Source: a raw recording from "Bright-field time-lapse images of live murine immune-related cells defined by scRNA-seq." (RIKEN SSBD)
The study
The depositors filmed single live mouse cells in bright field, then isolated each with an automated cell picker and assigned its type by single-cell RNA sequencing. One set covers three cell lines (T cell, leukemia, hematopoietic progenitor); the other covers primary peripheral blood mononuclear cells (CD4+ T, CD8+ T and B cells).

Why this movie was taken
It is one of many recordings pairing a live cell's appearance with its sequenced type. It shows one primary CD8+ T cell. No treatment, stimulus or control is recorded; medium, temperature and substrate are unknown. Greyscale transmitted light, Nikon Ti2-E inverted microscope, 20x objective, one focal plane, single panel, no fluorescent marker: brightness is optical contrast and depends on focus. 30 frames, 1 min apart, 0 to 29 min. The field is a 32 x 32 µm crop, enlarged 4x (bicubic) from 100 x 100 px to 0.08 µm per pixel, so true sampling is 0.32 µm. Contrast is fixed; no frames were dropped or averaged. The crop appears re-centred on the cell in each frame (inferred), so travel across the dish cannot be read. Any other cell in view is of unknown type.

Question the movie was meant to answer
What do the outline, size, internal texture and optical contrast of a single live CD8+ T cell look like over half an hour, and do they change?

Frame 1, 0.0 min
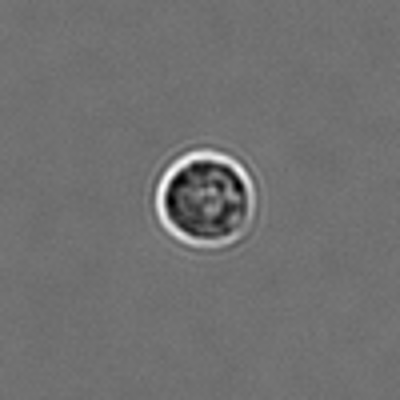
This CD8+ T cell is a cytotoxic lymphocyte taken from mouse blood. In its resting form, such a cell is mostly nucleus, wrapped in a thin shell of cytoplasm holding a few mitochondria and other organelles. Beneath its membrane, a contractile actin-myosin cortex is braced by ERM proteins, which in circulating lymphocytes help keep the cell round and studded with short microvilli. Chemoattractants briefly switch ERM proteins off and break that symmetry (PMC7073024), and the cell then polarises into a leading edge and a rear uropod within minutes; activation over days enlarges it. Here no stimulus is recorded, so the movie asks how stable an individual cell's form is over half an hour.

At the start the cell is in an unpolarised state, with a nearly circular outline about 7 µm across, no lamellipodium, uropod or blebs, and no neighbour in view. A sphere of that size holds a little under 200 µm³, close to naive human T cells (about 200 µm³) and far below activated ones (about 650 µm³; PMC10225623), though size cannot prove quiescence. The edge runs all the way round, which suggests an intact membrane, but its bright rim is nearly lost on one flank, beside paler patches in the interior. Those patches may be cytoplasm where the nucleus sits off-centre, and the mottling elsewhere probably combines clumped chromatin with organelles; a single focal plane without a marker cannot separate these from refraction by a spherical cell.

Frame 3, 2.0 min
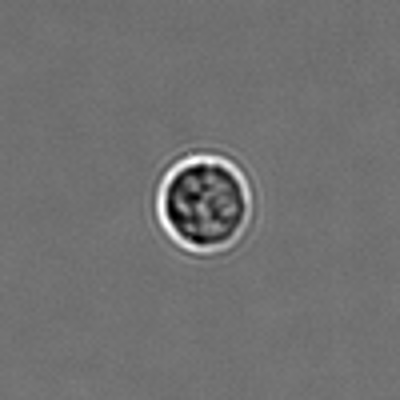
The CD8+ T cell is being carried along while it keeps its spherical, unpolarised form, and its interior is replaced within each minute. Relative to the faint fixed texture of the background, the cell shifts about 8 µm in each of these two minutes, in nearly the same direction. T cells can crawl this fast (about 10 µm/min in lymph nodes; PMC4865483), but crawling needs a leading edge and none is present, so a slow current or a tilted dish more probably moves a loosely held cell; stage drift is also possible. The outline stays near 7.1 µm across with no protrusion or bleb, so the cortex appears to hold its tension.

Inside, the mottling seen at the start gives way by 1 min to a different set of dark and pale patches, and again by 2 min, when coarser pale lobes are separated by dark spots. Chromatin in a resting lymphocyte nucleus is not expected to be rebuilt this fast. A cell that rolled without slipping over 8 µm would turn more than 120° and show a new face, so rolling is the simplest candidate; mitochondria and vesicles moving in the thin cytoplasm could add to this, and a small focus shift could mimic part of it. The pale marginal patches at the start did not persist, so they do not mark a stable cytoplasmic pole.

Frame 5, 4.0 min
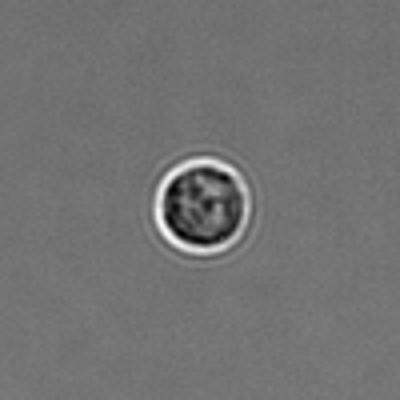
The CD8+ T cell is still holding an unpolarised sphere about 7 µm across, drifting roughly 8 µm a minute past the background, while the structures within it keep shifting. Its margin shows no lamellipodium, uropod or bleb, and a faint flattening of one shoulder at 4 min is under about 0.1 µm, so there is no sign that the cortex has relaxed or that the cell is responding to a polarising signal.

The interior becomes finely mottled at 3 min, then by 4 min shows broader pale areas around a dark central spot. Two dark spots near the middle could be the same ones throughout, both moving roughly half a micrometre between 3 and 4 min. That would mean only a modest turn, whereas rolling without slip over this distance would turn the cell by about 120°; the cell would then have to slide more than roll. The pattern as a whole matches no better from one minute to the next than between unrelated minutes, so chance resemblance is at least as likely, and rolling, organelle movement and small focus changes all remain open.

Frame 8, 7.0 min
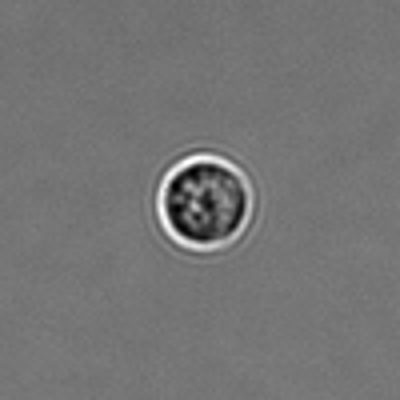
The CD8+ T cell remains an unpolarised sphere about 7 µm across, its cortex apparently still under enough tension to erase small irregularities. The margin looks slightly angular at 5 min but is smooth again by 6 min. The deviation is only about 0.15 µm, below what the optics resolve, so it may be a brief cortical fluctuation or an optical effect, and it does not grow into a bleb or leading edge. The cell keeps drifting in the same general direction but more slowly, 5 to 6 µm a minute.

The interior keeps reorganising from minute to minute. Two dark spots sit near the centre at 5 min, but neither can be followed confidently into the finer mottling at 6 min; rolling out of the plane remains possible, as do organelle movement and focus drift. At 7 min one side is coarsely mottled and the other smoother and paler, perhaps because nucleus and organelle-rich cytoplasm lie unevenly in this view. One frame cannot show that this is a lasting internal polarity, and the round outline gives it no support.

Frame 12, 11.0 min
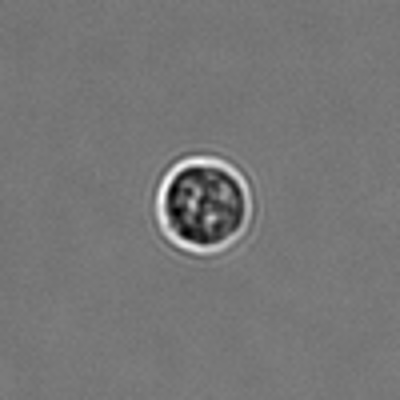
The CD8+ T cell holds its unpolarised sphere of about 7 µm while its interior is replaced each minute with no sign of settling. The side that looked smooth at 7 min carries distinct pale lobes by 8 min, so that asymmetry was not a lasting internal polarity. Elongated dark streaks appear at 9 min, differently oriented curved bands at 10 min, and coarse patches return at 11 min. The bands could be elongated mitochondria, nuclear folds or surface ridges, or optical overlap of smaller structures.

The drift slows to under 4 µm between 8 and 9 min and picks up to about 7 µm between 10 and 11 min, yet the texture is no better preserved in the slow minute. By 11 min the cell lies about 64 µm from its start, several times what thermal motion should give a free sphere of this size, so the travel has a steady cause outside random jostling. Thermal motion alone should still turn such a sphere by tens of degrees a minute, though adhesion would slow it. Turning by either route could explain why features cannot be followed, but organelle movement and focus drift remain possible, so the changing texture does not by itself show activation or even metabolic activity. The lower margin is slightly angular at 11 min, by about 0.1 µm, too little to call a protrusion.

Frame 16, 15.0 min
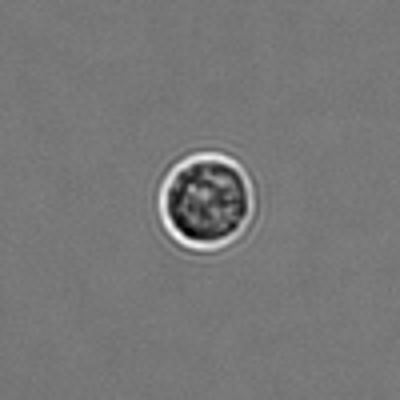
The CD8+ T cell keeps its unpolarised sphere of about 7 µm and drifts on at 5 to 7 µm a minute, and its interior may briefly show the cell spinning about the viewing axis. A pale spot beside a dark one at 12 min has a similar pair at 13 min, and pale spots at 14 and 15 min could continue its path around the cell's centre, by roughly 50° in each of two minutes, then about 20°. Thermal rotation allows this, but it is not the motion expected of a cell rolling across the dish, which would carry structures over the face and out of view. The dark partner and most other patches do not clearly follow: a 50° turn gives a weak overlap of the whole pattern for 12 to 13 min and none for 13 to 14 min. A chance match is therefore the likelier reading, and organelles may also be moving.

The finer, softer mottling at 14 and 15 min could be another face of the cell or a slight focus change. A dark crescent inside one margin keeps roughly the same side from 12 to 14 min while the texture changes, and the rim opposite is dimmer throughout, so uneven illumination is more likely than a cytoplasmic pole. No lamellipodium, uropod or bleb appears.

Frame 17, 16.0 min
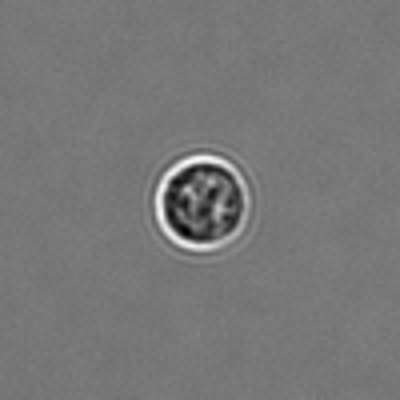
The CD8+ T cell remains an unpolarised sphere about 7 µm across, and in this minute part of its interior seems to hold still while the rest changes. The pale spot about 1.5 µm from the centre at 15 min has a match in almost the same place at 16 min, as does a dark spot near the centre.

Meanwhile the cell moves about 4.5 µm past the background. Rolling that distance without slipping would turn it by about 70° and carry both spots away, so if they are the same structures the cell slid rather than rolled. Rolling then cannot explain why the opposite half now carries a new dark bar, roughly 1 µm long, and a broad pale lobe; mitochondria or vesicles moving in the thin cytoplasm would fit such a local change. The coarser contrast could also come from a slight focus shift, and with so many similar patches the matches may be chance: the two patterns overlap only about as well as the better pairs of unrelated minutes. The smooth margin still shows no protrusion or bleb, so nothing suggests activation.

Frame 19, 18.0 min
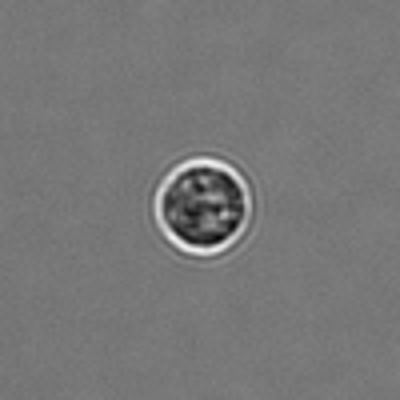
The CD8+ T cell shows a slight, brief irregularity at its edge, then returns to a smooth, unpolarised sphere about 7 µm across. At 17 min one shoulder is flattened by under 0.2 µm and the lower margin faintly dented; by 18 min neither remains. A small fluctuation of the cortex, with tension restoring the round shape, would fit: in other work naive T cells behave like viscous drops whose cortical tension rounds them up (PMC10225623). The dent lies between two dark patches just inside the edge, however, so organelles or surface folds there could instead be distorting the optical rim without the membrane moving. Nothing extends outward as a bleb or leading edge.

The cell drifts faster again, 7 to 8 µm a minute. The possible stillness of half the interior at 16 min did not last: scattered small pale spots replace it at 17 min, then pale and dark bands run across the cell at 18 min. Those earlier matches were therefore either a brief pause or chance. Rolling or rocking with some organelle movement still fits, but these bands cannot be traced to earlier spots, and focus may also vary.

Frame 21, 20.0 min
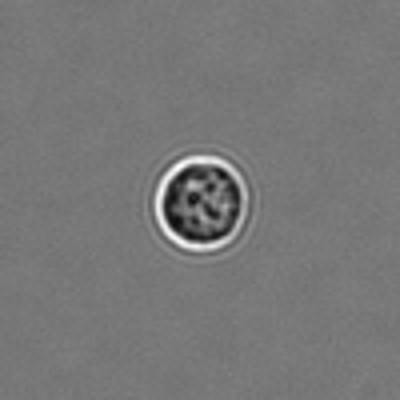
The CD8+ T cell stays a smooth, unpolarised sphere about 7 µm across, while its interior first seems to turn in view and then is replaced. Between 18 and 19 min the pattern as a whole overlaps best after a turn of about 20° about the viewing axis, better than almost any pair of unrelated minutes, so the cell or its nucleus may have spun by that much while drifting about 5 µm; over many minutes one such overlap could still arise by chance. By 20 min the link is lost. The margin has also drawn in slightly, to about 7.0 µm from a little under 7.1 µm at 18 min. This could be slight shrinkage or a small focus change. No bleb or leading edge forms.

At 19 min a faint curved line partly encloses a finely mottled region; this could be a nuclear fold or edge, but it is not recognisable a minute later. By 20 min several compact dark spots and a short bar, each under about 1 µm wide, stand out from a paler centre with a darker surround. Mouse nuclei are known for dense heterochromatin clusters (chromocentres), so these may be chromatin brought into view by rolling or a focus shift. Mitochondria or vesicles could look the same without a marker. Chromatin clusters should keep their spacing as the nucleus turns, but these spots have no clear match at 19 min, so that cannot yet be tested.

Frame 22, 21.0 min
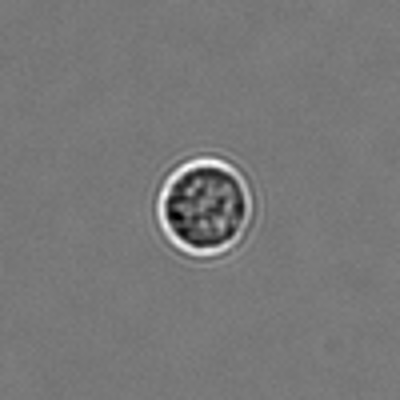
The CD8+ T cell stays a smooth, unpolarised sphere about 7 µm across, and its interior offers only a weak test of the chromatin idea. Relative to the cell's centre, the large dark spot, the short bar, a smaller spot and a dark patch inside the margin all have possible matches at 21 min, each shifted about 0.5 to 1 µm toward the same side with roughly similar spacing. A modest roll of the cell or its nucleus, carrying chromocentres together, would fit.

The evidence is thin, though: the bar has changed its slant, the second spot near the large one has no clear match, and the marginal patch has become darker. The cell also drifted nearly 5 µm in this minute, which without slipping would turn it by almost 80°, far more than those small shifts, and the whole pattern resembles the previous one no more than unrelated minutes do. Organelle movement or a focus shift may contribute, but chance matches are at least as likely. One lower flank is flattened by less than 0.2 µm, so no bleb or leading edge is shown.

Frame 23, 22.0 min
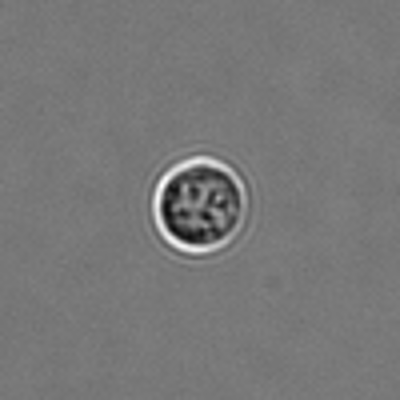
The CD8+ T cell now shows a very shallow point on one side of its edge, with flatter flanks next to it, while the rest stays round and about 7 µm across. The point rises less than 0.2 µm at the outer edge of the rim and only about half that along its crest, no more than the irregularity at 17 min. A small local imbalance of cortical tension, a membrane fold turning into view, or a change in how the rim refracts could produce it. It is too small to call a bleb or leading edge, and one frame cannot show that it lasts.

The drift becomes visible directly: a faint mark beyond the cell moves about 7 µm closer between 21 and 22 min, exactly as the background texture does, so the T cell is moving toward it. The chromatin idea gains little. A pale and dark pair in the upper half stays almost in place, while the large marginal spot could correspond to a smaller one about 1 µm further in. A roll about an axis near that pair might do this, but the spot's distance from the bar seems shorter and the bar has broken up, so moving organelles, focus drift or chance matches remain as likely.

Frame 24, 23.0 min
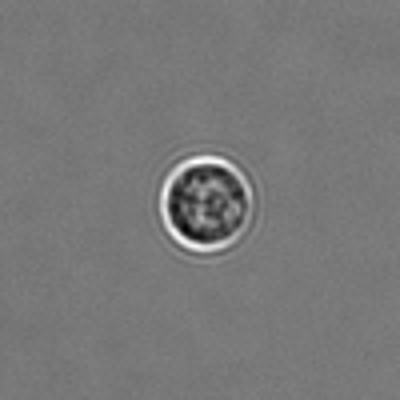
The CD8+ T cell has lost the shallow point at its edge and is again a smooth, unpolarised sphere about 7 µm across. The point was therefore not the start of a bleb or leading edge. Cortical tension may have pulled the membrane flat, or a fold may have rolled out of view; one frame per minute cannot separate these.

Inside, the compact dark spots of 22 min give way to a softer pattern, with a dark, broken ring roughly 1.5 µm wide around a pale spot near the centre. A pale spot flanked by dark patches lay about 0.7 µm further out a minute earlier, so a modest roll could have carried it inward. The cell drifted nearly 7 µm in that minute, however, which without slipping would turn it by more than 100°, and the two dark spots below have no clear match, so the chromatin idea again gains no support. The ring could be a vesicle, chromatin around a nucleolus, or a small structure slightly out of focus.

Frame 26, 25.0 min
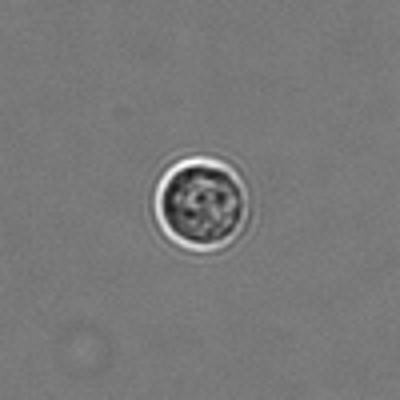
The CD8+ T cell remains an unpolarised sphere about 7 µm across and drifts past fixed landmarks. Relative to the background it moves about 4 µm between 23 and 24 min and nearly 8 µm by 25 min. The small faint mark it was approaching at 22 min reappears on its far side at 25 min, where the drift predicts, so the cell has passed over or under it. A slight flattening of one shoulder at 25 min is under 0.1 µm, so the cortex still appears taut, with no bleb or leading edge.

The ring seen inside the cell at 23 min is gone by 24 min, replaced by coarse dark patches in an arc around a paler centre, so it was not a structure that stayed in view, such as a large, fixed vesicle. By 25 min three compact dark spots stand about 1.5 µm apart, with a pale curve beside the central one. They resemble chromocentres, but their spacing does not match the 24 min patches well, so rolling, organelle movement and focus drift cannot be separated.

A faint, blurred ring, just entering view at 24 min, lies about 15 µm away at 25 min. It shifts with the background, so it is probably a stuck cell or particle, or a mark in the optics, outside the focal plane. It does not touch the T cell, which shows no turning or reaching toward it.

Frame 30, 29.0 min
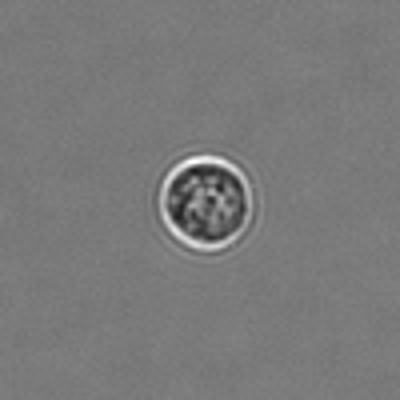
The CD8+ T cell ends the half hour almost as it began, an unpolarised sphere about 7 µm across. Its edge is angular at 26 and 27 min and flat on one lower flank at 28 min, by at most about 0.2 µm, then rounder again by 29 min. Small cortical fluctuations under tension would fit, with no bleb or leading edge. Its measured diameter has slipped from 7.1 µm in the first 15 min to just under 7.0 µm, mostly between 16 and 24 min. That would be a loss of about 5% of volume if real, but the rim also became narrower and dimmer, so a slow focus change explains it as well as water loss does.

The cell is still drifting, 5 to 8 µm a minute, and ends about 174 µm from where it started. Between 25 and 26 min the blurred ring and the tiny faint spot both shift about 5.5 µm with the background, so they are fixed in the dish or optics. Thermal motion should carry such a sphere only about 20 µm in this time and in no set direction, so a slow current or tilt probably moves a loosely held cell, though stage drift is possible. If it rolled without slipping, it would turn about 90° to 120° each minute, enough to replace the visible texture.

The interior indeed changes every minute, from bars at 27 min to fine mottling at 29 min, but organelle movement and focus drift remain unresolved. Nothing shows activation; the stable round outline fits a resting cell without proving it.

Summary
A small blood lymphocyte keeps its shape through an actin-myosin cortex under tension; polarising signals loosen that cortex, letting a leading edge and uropod form. None formed here. From 0 to 29 min this CD8+ T cell stayed an unpolarised sphere about 7 µm across. Its margin sometimes became slightly angular or flat, as at 5, 17, 22 and 26 to 28 min, by at most about 0.2 µm, each time briefly. Cortical tension probably restored the circle, although tension was not measured.

The cell was not still. Relative to the fixed background it drifted 4 to 8 µm in every minute, always in the same general direction, and ended about 174 µm away. It stayed round, so it was probably carried rather than crawling.

The interior was largely replaced each minute, and its pattern resembled the previous minute hardly more than any unrelated one. The best exception is a possible turn of about 20° between 18 and 19 min. Rolling of a loosely held cell probably contributes, but organelle movement and focus drift cannot be separated from it. Chromocentres remain a possible identity for some spots.

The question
The movie answers it partly. Descriptively, the outline is clear: a smooth, nearly circular margin without lamellipodium, uropod or bleb. This is not because such shapes would be missed: another CD8+ T cell of the set shows long protrusions for its first 12 min. Diameter was steady at 7.1 µm for 15 min, then fell to just under 7.0 µm by about 24 min. That would be about 5% of volume, but the rim narrowed and dimmed as well, so focus change may explain it. The bright rim and darker interior persist, consistent with an intact cell, while internal texture changes throughout.

The cause of that change is not answered, because nothing is labelled and only one plane was imaged. One cell cannot show which features distinguish CD8+ T cells, nor prove quiescence.

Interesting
1. The cell travels steadily without polarising (high confidence for movement relative to the background, moderate for a passive cause). CD8+ cells recorded on the same and on another plate drifted 190 and 168 µm in a similar direction, whereas a polarised CD4+ cell on a third plate moved less than 1 µm. A shared current or tilt would fit; stage drift during some recordings is not excluded. The uncropped field, with beads and fixed cells beside live ones, would decide.

2. The interior is replaced within a minute while the outline holds. Rolling could explain this (moderate confidence): the stationary CD4+ cell kept most of its texture from minute to minute. A CD8+ cell that stopped drifting still changed its texture, however, so travel is not the whole explanation. Label DNA, mitochondria and a surface spot, image every second in several planes, and compare tethered, ATP-depleted and fixed cells.

3. The slight narrowing after 16 min may be water loss or focus drift (low confidence). Focus stacks or a volume marker, with medium osmolarity monitored, would separate them.

